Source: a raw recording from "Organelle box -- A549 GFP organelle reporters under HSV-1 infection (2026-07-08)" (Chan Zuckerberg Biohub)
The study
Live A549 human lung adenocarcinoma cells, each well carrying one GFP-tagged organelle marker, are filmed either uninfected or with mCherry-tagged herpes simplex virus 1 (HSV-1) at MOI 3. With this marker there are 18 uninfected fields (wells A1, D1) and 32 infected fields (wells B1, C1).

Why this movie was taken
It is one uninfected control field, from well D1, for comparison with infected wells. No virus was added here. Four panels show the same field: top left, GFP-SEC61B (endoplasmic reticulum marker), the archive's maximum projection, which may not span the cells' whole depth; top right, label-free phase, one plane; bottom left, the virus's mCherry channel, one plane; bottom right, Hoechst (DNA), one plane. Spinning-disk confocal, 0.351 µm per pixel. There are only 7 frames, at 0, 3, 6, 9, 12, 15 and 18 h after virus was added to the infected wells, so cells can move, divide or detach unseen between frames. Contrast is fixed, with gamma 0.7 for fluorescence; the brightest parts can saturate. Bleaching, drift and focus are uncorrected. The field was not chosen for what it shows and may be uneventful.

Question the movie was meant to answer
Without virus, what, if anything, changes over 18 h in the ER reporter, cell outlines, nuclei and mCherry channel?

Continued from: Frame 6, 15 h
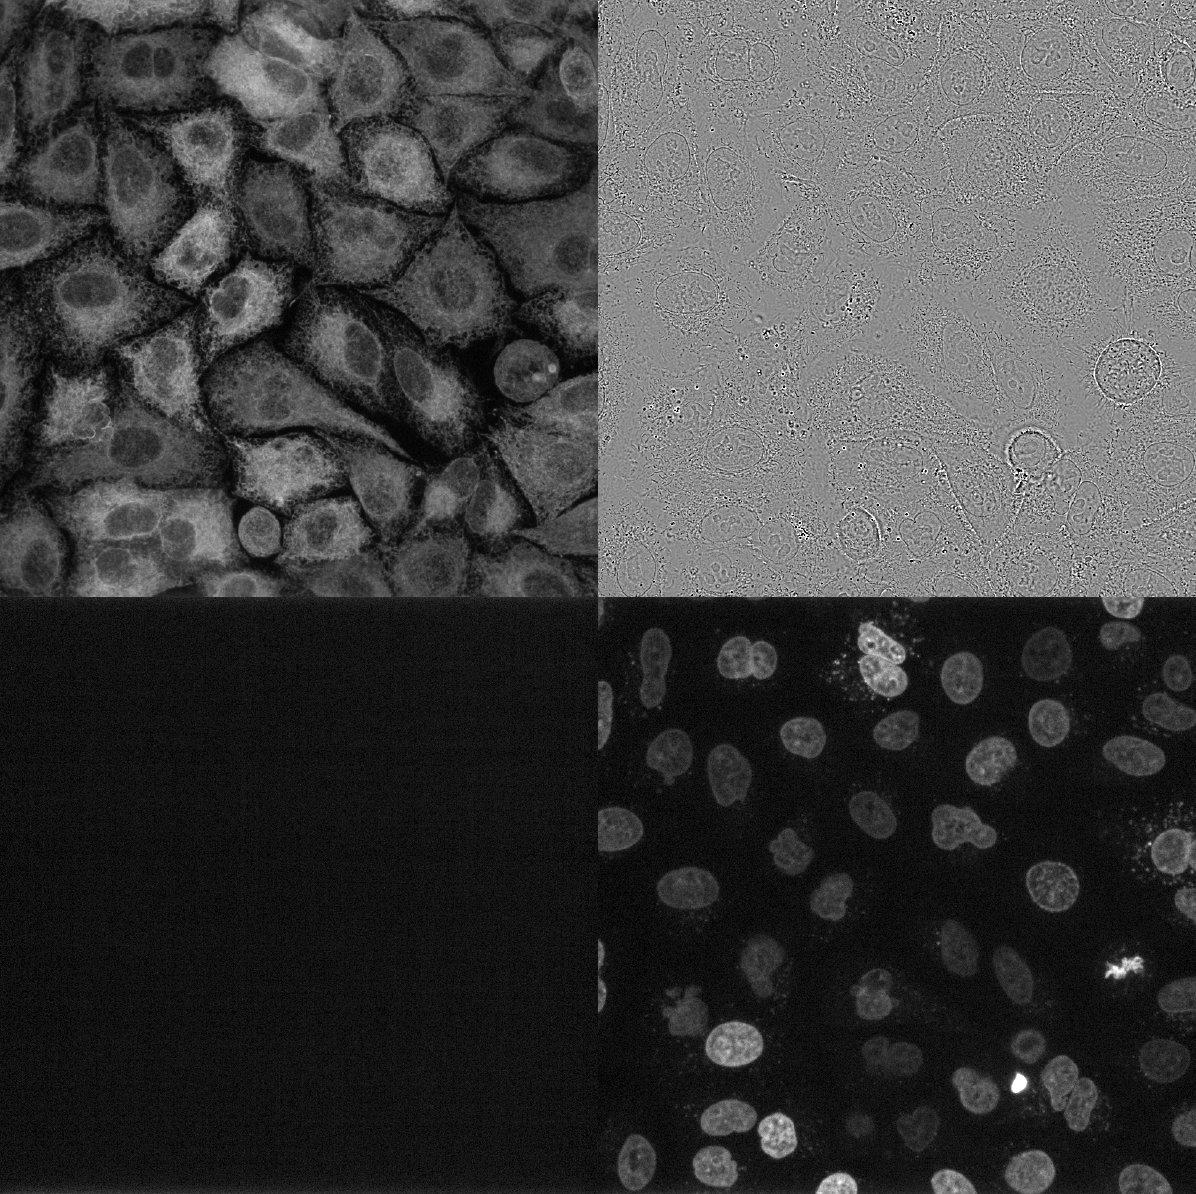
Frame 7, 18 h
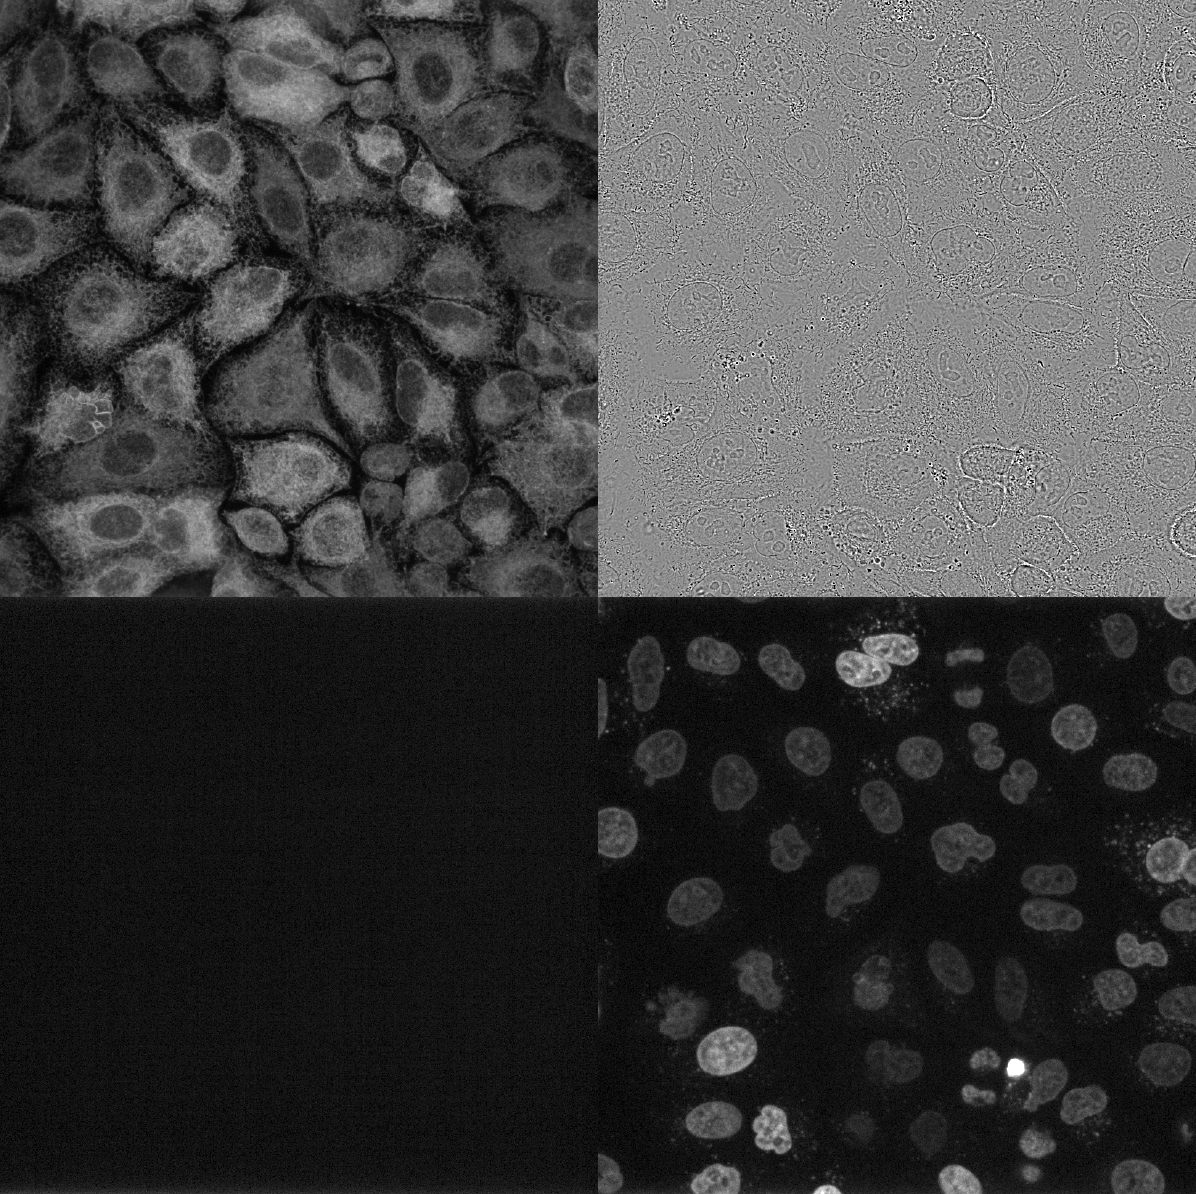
The uninfected cells divide heavily again, so proliferation continues to the last frame. The 15 h prometaphase cell has probably left two daughters, one with a bilobed nucleus. The cell with speckled DNA is now two cells with SEC61B-rimmed nuclei and a border between them, supporting prophase and showing that mitosis and envelope rebuilding can fit within 3 h. A cell right of the bright upper pair is in telophase, its chromosomes in two compact bars. The spindle-shaped cell has given way to two small cells with compact chromatin and reporter ER, best read as its late-telophase daughters. In the upper left, a cell with two touching nuclei is replaced by two separate, spread cells with one nucleus each; an unseen division or late separation could do this. Paired small cells elsewhere, including two with dense ER, imply more divisions.

The tiny round cell has flattened into a spindle with a visible nuclear outline, so it is probably alive and attached. One lower-left nucleus becomes more deeply lobed without visible division, so interphase deformation may add lobes. SEC61B lines sharpen around another lobed nucleus, probably marking envelope folds.

The rounded, reporter-negative cell can no longer be identified, so its fate is open. The condensed DNA clump persists as the remnant present since 0 h. mCherry stays at background throughout: without virus, ER, shape and nuclei still change substantially.

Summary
SEC61B sits in the Sec61 channel of an ER that is continuous with the nuclear envelope, so in these uninfected cells the reporter follows both. From 0 to 6 h, spread cells migrated and flattened into gaps, carrying lacy ER into their margins. At 6 h the central cell rounded with a chromosome plate, and its ER gathered at the periphery without a nuclear rim. By 9 h it had two SEC61B-rimmed nuclei, while another cell was in late anaphase or telophase. That cell's daughters had re-spread by 12 h. Further mitoses followed at 12, 15 and 18 h. The sheet became more crowded: nuclei rose by roughly a quarter, and the area without reporter ER fell from 19% to 2% of the field. New daughters often had dense ER, but average reporter brightness did not rise.

One body was probably dying from the start; its remnant persisted beside the spindle-shaped cell and is the condensed DNA clump of 15 and 18 h. The reporter-negative cell rounded with ring-like DNA at 15 h and could not be found at 18 h, so its fate is unknown. No new death is established.

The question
Without virus, the ER reorganizes with spreading and mitosis, and outlines cycle between spread, rounded and re-spread (6, 9, 15 and 18 h). Nuclei multiply. Many are lobed from 0 h, but lobing is not fixed: several old lobed nuclei enlarged and smoothed, while new daughters appeared lobed. The mCherry channel stays at background in every frame, with no cell-shaped signal. I see no general ER collapse or sheet-wide rounding.

The movie answers clearly for mitosis and mCherry, and partly otherwise. Three-hour gaps hide most divisions and deaths, uncorrected bleaching and focus weaken brightness trends, and one field cannot give rates. In one infected field from well B1, mCherry filled many cells and most cells had rounded by 18 h, with DNA stain at many nuclear rims. That contrasts with this sheet, but one field is only a guide. Individual rounding, dense ER and lobed nuclei need no virus.

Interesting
1. One cell with two nuclei or lobes is replaced by three cells between 6 and 9 h. The tiny one is round at 15 h but spread at 18 h. This could be a multipolar division producing a viable cell with little DNA. Confidence is moderate; five-minute imaging with labelled tubulin and histone, then chromosome counting, would test it.

2. Nuclear lobes appear and relax. One trilobed nucleus grew from about 190 to 265 µm² over 18 h while smoothing, probably as a young nucleus expands and its cell spreads. Yet sharp SEC61B lines cross a lobed nucleus at the lower left at 15 and 18 h, and could be envelope folds or ER trapped between lobes after mitosis. Confidence is high in the shapes, low in their causes. Z-stacks with lamin staining, and imaging without Hoechst to exclude dye or light damage, would help.

3. Two nuclei in one cell need not mean arrest. The right-edge cell with paired nuclei shows no division through 18 h, but the upper-left cell with two touching nuclei is two cells by 18 h. A549 cells have wild-type p53 [PMC6835885], which can arrest tetraploid cells [PMC4224386], although other work found no general tetraploidy checkpoint [PMC554097]. Confidence is low; longer tracking with p21 staining and p53 knockdown would test it.

